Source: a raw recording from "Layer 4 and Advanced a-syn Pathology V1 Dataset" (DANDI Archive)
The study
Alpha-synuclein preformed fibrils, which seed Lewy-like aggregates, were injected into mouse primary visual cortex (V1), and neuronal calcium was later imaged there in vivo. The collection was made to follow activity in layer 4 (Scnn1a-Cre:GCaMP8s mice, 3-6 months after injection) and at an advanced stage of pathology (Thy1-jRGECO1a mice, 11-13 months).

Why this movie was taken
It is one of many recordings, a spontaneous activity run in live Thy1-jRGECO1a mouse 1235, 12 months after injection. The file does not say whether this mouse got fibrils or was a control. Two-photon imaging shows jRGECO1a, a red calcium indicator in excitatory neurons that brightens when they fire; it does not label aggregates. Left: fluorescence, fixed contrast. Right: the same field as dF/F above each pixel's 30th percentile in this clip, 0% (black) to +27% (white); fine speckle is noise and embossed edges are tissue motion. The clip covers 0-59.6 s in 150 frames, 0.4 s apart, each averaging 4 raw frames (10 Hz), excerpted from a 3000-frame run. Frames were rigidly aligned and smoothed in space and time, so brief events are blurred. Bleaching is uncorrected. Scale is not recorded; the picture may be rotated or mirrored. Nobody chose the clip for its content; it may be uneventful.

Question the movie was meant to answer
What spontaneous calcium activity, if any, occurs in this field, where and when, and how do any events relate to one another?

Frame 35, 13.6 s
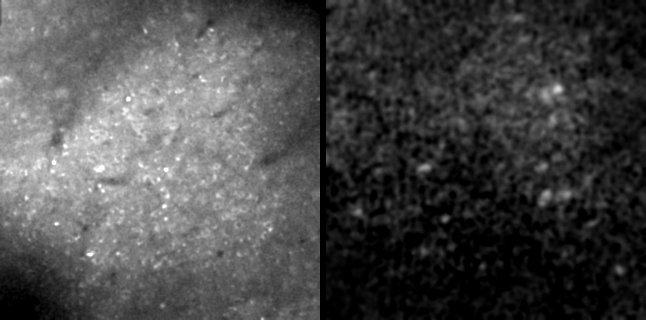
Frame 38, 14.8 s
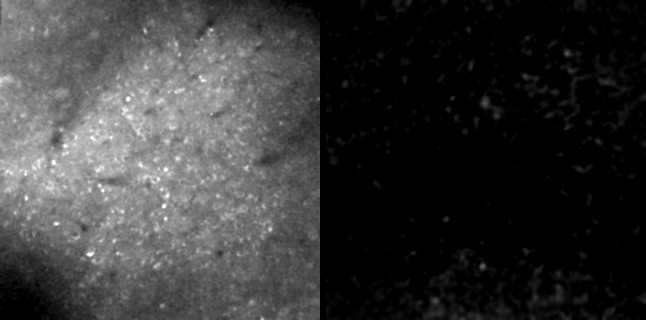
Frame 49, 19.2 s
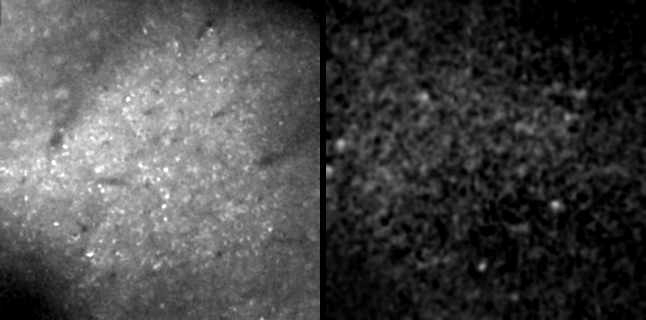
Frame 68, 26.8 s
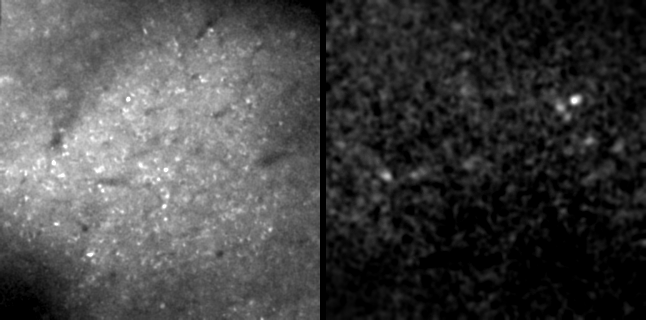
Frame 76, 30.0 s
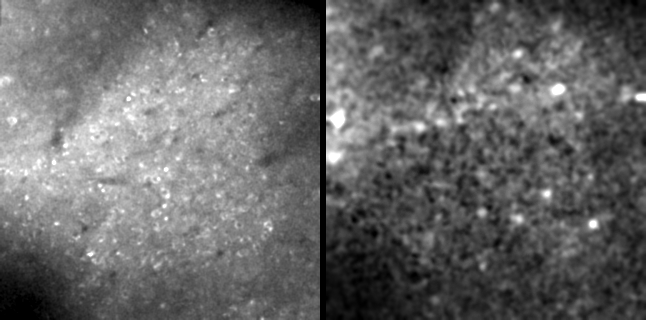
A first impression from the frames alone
The same two distant sites brighten together at about 8.4 s and again at about 38.4 s. Seen: the strongest early transient (8.0-8.8 s) has a flank partner. At 38.4 s a site at the same upper-middle position is raised again while the flank position is at the display ceiling, and I do not see this combination in the other sampled frames. The notes treat these as unrelated events 30 s apart. Inference: it could be a recurring two-cell ensemble, as known from spontaneous cortical activity. It could also be one displaced tissue position that brings the same two structures into view, because a thin registration-like strip marks the field edge at both times. Either reading matters: the first is structure beyond staggered firing, the second would weaken the 8.0-9.6 s evidence for real firing.

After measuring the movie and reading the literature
Two neurons flash together twice, probably unspecific
Two well-separated nerve cells in a mouse's visual cortex lit up within about a second of each other on two occasions 30 seconds apart, but many cells share the same busy moments, and a match like this is expected by chance somewhere among thousands of cell pairs.

The test that would settle this, counting the same pair through all 3000 raw frames with shifts and depth, cannot be run; only 600 raw frames were excerpted. What follows concerns one pair of sites and two coincidences.

The brightening is real, but the first reader's pairing needs correcting. Upper-middle site A rises at frames 20-24 and more weakly at 96-98. At 8.4 s exactly the brightest flank spot is C, which never returns at 38.4 s. The partner that returns is B, peaking one or two frames after A both times. Footprints of the two rises correlate at 0.81 for A and 0.91 for B, so these are most likely the same two cells.

Displacement does not account for the brightness. The rises survive a gradient and blur fit, and regression on shift, strip and image components, at 3.8 robust SD or more. The edge strip is nevertheless not irrelevant. All eight A and B rises fall in strip bouts, which cover 48% of the clip (p = 0.007), and the strip tracks the population event rate (r = 0.50). The cells seem to fire when the whole field is active. Movement or arousal would fit but is untested, and depth was not measured.

The ensemble reading is not supported. Among 121 detected sites, 8 of 7037 distant pairs coincide at least twice, against 6.2 expected with event times and site counts kept (p = 0.30). B also fires without A. Three of four early sites recur later, but the best such overlap is expected by chance (p = 0.86). Several results point the other way: at one-frame tolerance 7 pairs repeat against 3.0 (p = 0.05), circular shifts give p = 0.036, and a pair named in advance would have p = 0.0045. Injected pairs show that the count cannot detect a single real pair. I give a genuine assembly about 20%.

Processing matters. Averaging 4 raw frames and 1-2-1 smoothing blur timing, so the 0.4-0.8 s lag is near the resolution limit and coincidences are broadened. They would not create two distant soma-shaped rises. The 60-s excerpt limits the count to two, and clipping makes amplitudes minima.

In three other movies recurring distant pairs were absent, marginal, or nominally above chance in another mouse (p = 0.047, uncorrected), and A and B could not be located. No source paper was found. Recurring ensembles in mouse V1 are established (PMC8376248), so nothing new is left. With injection status unknown, nothing can be tied to synuclein.

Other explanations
1. Genuine recurring assembly, A-B with (184,286) as possible third member. For: p = 0.0045 for a pre-named pair, A-before-B both times, third site shared, +-1-frame count 7 against 3.0 (p = 0.05). Against: n = 2 occurrences, whole-field counts at chance at +-2 to +-4 frames, best-window overlap p = 0.86, B also fires alone. About 20%.

2. Tissue displacement or focus producing the rises. For: strip at both times and at every A/B rise (p = 0.007), local displacement at B up to 0.67 px at frame 97, image correlation down to 0.91 at frames 98-99. Against: rises survive shift, strip, gradient and principal-component regression at 3.8 SD or more; shift-matched frames are flat; A and B peak on different frames. Depth was not measured directly. About 7%.

3. Different cells at the two times. For: A's 1.5 px offset, clipping, a neighbour at (61,177) bright in frames 94-96. Against: footprint correlations 0.81 and 0.91. About 3%.

Shared state drive is part of the main explanation, not a separate rival. Against it as sole cause: 8.4 s is sparse (3-6 events per 2 s), and the larger 30 s burst does not raise B (-0.04).

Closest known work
PMC8376248 (opened, passages read), nearest: two-photon layer 2/3 ensembles in awake mouse V1. Same: recurring coactive neurons in spontaneous activity, pairs tested against circularly shifted rasters. Differs: GCaMP6, many repeats over days, no synuclein. Nothing is left as new here beyond the example itself.

PMC8643497 (opened, passages read): striatal PFF mice, somatosensory cortex. Same: in vivo calcium imaging after fibrils, pair correlations against shifted data. Differs: group-level correlations, unchanged in stationary epochs and raised during whisking; no repeating pair.

PMC6181368 (opened, passages read): Thy1-jRGECO1a characterisation, V1. Indicator half-decay about 110-180 ms, so 1-2 s events here imply sustained or repeated firing plus smoothing (inference). No recurring pairs in the passages read.

PMC3689151 (not opened; abstract opening): repeating multineuron sequences in CA3 ex vivo; different tissue and far finer timing.

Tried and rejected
- C as the repeating partner: absent at 38.4 s.
- Motion/focus as the source of the brightness: rises survive the regressions, but depth was never measured directly.
- The strip as irrelevant: my first view, withdrawn; it tracks A, B and population rate.
- Ensemble from circular shifts (p = 0.036): weakened by a null that keeps bursts (p = 0.30), although the +-1-frame version stays at p = 0.05.
- Three-site overlap (p = 0.001): windows chosen post hoc; best overlap p = 0.86.
- Matching cells across sessions: whole-field correlation only 0.17 and 0.16, inconsistent at finer filtering.
- First motion script failed on a library argument, rewritten.

